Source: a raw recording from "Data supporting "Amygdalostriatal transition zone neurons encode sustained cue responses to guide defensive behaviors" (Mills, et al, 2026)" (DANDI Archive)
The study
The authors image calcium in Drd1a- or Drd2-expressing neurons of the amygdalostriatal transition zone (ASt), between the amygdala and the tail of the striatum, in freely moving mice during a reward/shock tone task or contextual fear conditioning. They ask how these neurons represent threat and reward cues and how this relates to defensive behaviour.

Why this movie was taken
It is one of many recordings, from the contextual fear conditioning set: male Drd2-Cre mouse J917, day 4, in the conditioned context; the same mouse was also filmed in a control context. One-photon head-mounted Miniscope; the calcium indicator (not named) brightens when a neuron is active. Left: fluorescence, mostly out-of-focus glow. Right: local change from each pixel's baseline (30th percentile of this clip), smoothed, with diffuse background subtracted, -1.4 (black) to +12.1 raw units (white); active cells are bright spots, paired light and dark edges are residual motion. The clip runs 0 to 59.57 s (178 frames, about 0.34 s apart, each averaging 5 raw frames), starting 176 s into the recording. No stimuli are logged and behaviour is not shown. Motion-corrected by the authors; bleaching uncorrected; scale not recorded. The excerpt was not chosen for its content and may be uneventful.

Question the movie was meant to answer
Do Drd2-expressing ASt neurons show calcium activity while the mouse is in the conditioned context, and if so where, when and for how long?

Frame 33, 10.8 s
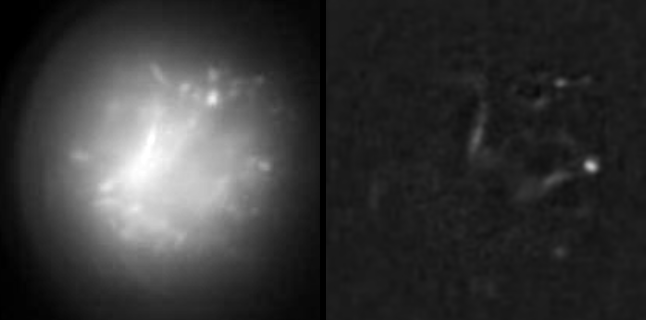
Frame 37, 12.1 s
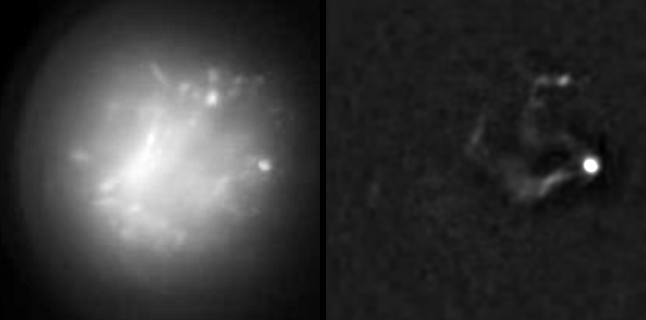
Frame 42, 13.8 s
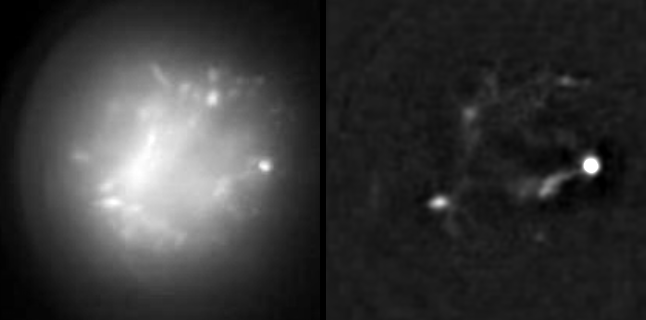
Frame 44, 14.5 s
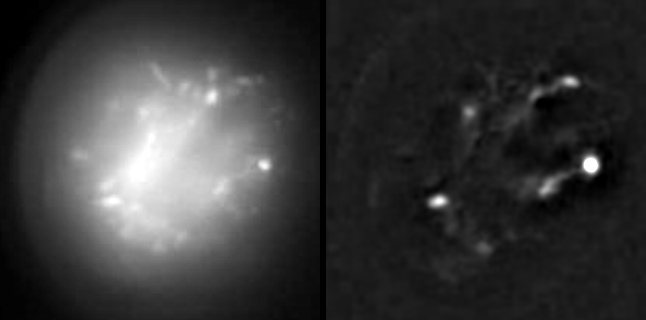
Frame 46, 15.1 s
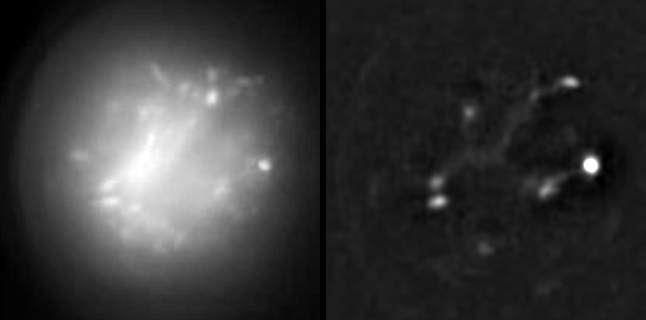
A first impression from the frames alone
A soma-locked band and partial ring reappears with both bursts of one neuron. Seen: at 10.8-14.5 s and again at 58.9-59.6 s, the first soma's burst comes with the same band, a diffuse far end and soft arcs around a dark area. The pattern is absent in the sampled frames of the quiet interval. Other strongly bursting cells, such as the one at 46.4 s, do not produce it. Inference: the recurrence points to fixed anatomy and not random motion. It could be this cell's dendrites or axon, or a patch of out-of-focus neuropil driven by the same afferents, with the dark area a vessel shadow or background-subtraction trough. If neuropil, this cell's bursts mark moments of wider local input that the compact somata do not show.

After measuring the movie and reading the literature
One neuron's bursts light up a nearby band
In all four bursts seen of one bright neuron, two in each room, the same band and patch beside it lit up within about a third of a second, most likely because they are mainly that neuron's own branches, though its branches were not traced.

One bright Drd2+ neuron at the edge of the lens burst four times in the two one-minute clips of this mouse, twice in each context. In 4 of 4 bursts a band running from the soma and a blurred patch at its far end lit up with it. Two of these bursts are cut by a clip edge. Whether the band belongs to the neuron is untested: nothing here traces a branch.

The co-activation is real. The maps match in unsubtracted fluorescence, within the clip (r=0.83) and across contexts (0.89 and 0.85; 0.61 for a truncated burst), while 70 quiet-interval maps reach at most 0.38. With a template from the other session, band plus far patch never passes 0.19 of burst size in 290 frames outside the bursts. Motion was sub-pixel at the conditioned onsets. Averaging and subtraction did not make the band, since it is in the raw panel, but five-frame averaging hides any lead shorter than about 0.3 s, and the short excerpts limit the count.

The ring is weaker than described. The dark centre brightens in raw fluorescence and is mostly a trough left by background subtraction. The left patch and upper arcs also rise without this soma, to 0.62 and 0.54 of burst size, and a separate source supplies part of one arc. A second cell on the band has its own overlapping process.

I infer that band and far patch are mainly this neuron's own processes, partly out of focus (about 75%). They start with the soma and, in the two bursts whose decay is visible, fall to half about 3 s before it. Thin processes should do this, as PMC6338468 reports for striatal cholinergic neurons. The second cell's process also decayed first in 2 of 2 bursts, though faintly. Expression was Cre-dependent, so labelled afferents are unlikely.

Several results count against a firmer claim. The fit of the soma as a leaky integral of the band is good but post hoc, and neighbouring regions fit nearly as well. The first burst also raised fluorescence at a distance. In three other soma-streak pairs the streak peaked after the soma, so I claim no general rule. Shared Drd2+ neuropil remains possible (about 20%).

The source paper, by text search, does not discuss dendrites or neuropil. Signals from dendrites in striatal one-photon imaging are known (PMC6338468). What is left is one example in one ASt neuron, of use mainly as a caution that a cell's branches may overlap other cells' regions.

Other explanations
(1) Local Drd2+ neuropil of several co-active cells, this soma being one, about 20%. For: diffuse far end, wider rise in burst 1, and left patch and arcs that also rise alone. Against: band plus far patch never rose above 0.19 in 290 frames without the bursts, and it did not lead the soma by the 2 s reported for cholinergic neuropil in PMC6338468. Four bursts cannot exclude a tightly coupled group.
(2) Motion or focus shift, under 2%: sub-pixel at conditioned onsets, single-signed, lasts seconds.
(3) Display processing: rejected for band and far patch, which are in the unsubtracted panel; accepted for most of the darkness of the 'hole'.
(4) Scattered soma light alone: unlikely, since the band is asymmetric and decays 3 s earlier.
(5) Cell 2 alone: rejected for the far patch (-0.5 and 0.9 in its own two bursts); it does contribute to the near and middle band.
(6) Vessel shadow: no vessel map, neither needed nor excluded.

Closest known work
Nearest: PMC6338468 (opened by passages), one-photon microendoscopy of striatal cholinergic neurons in freely moving mice. Same: signal outside somata attributed to spikes spreading into dendrites and axons, with faster decay than somata, explained by surface-to-volume ratio. Differs: there the neuropil is field-wide and leads somata by about 2 s; here it is local, tied to one soma and without a measurable lead. What is left as new: only the single example in a Drd2+ ASt cell, repeated across two contexts.
PMC5871355 (CNMF-E, opened by passages): neuropil and out-of-focus background in striatal recordings, and detection of somas versus dendrite or axon segments; no soma-locked arbor in ASt.
PMC7384547 (opened): footprint curation, no direct bearing.
PMC6974354 (abstract only, not opened): soma-dendrite coupling in cortical layer 5.
Ten title/abstract searches found no such report in ASt.

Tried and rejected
Subtracted-panel arc ROIs correlated negatively with the soma (-0.45, -0.51): they lie in the subtraction trough, so raw maps were used. Regression maps agree between contexts (r=0.74) but include anticorrelated distant cells; not relied on. The band's earlier half-rise comes from the soma's longer climb, not an earlier onset. Automated extent measures in other mice merged cells with glow. My first draft listed five cells with their own processes; the timing check supports only cell 2. The soma is the largest and among the slowest of those measured (17 px; half-decay 4.4 s, others 1.0-4.8 s), which could suit a cholinergic or over-filled cell; untested.

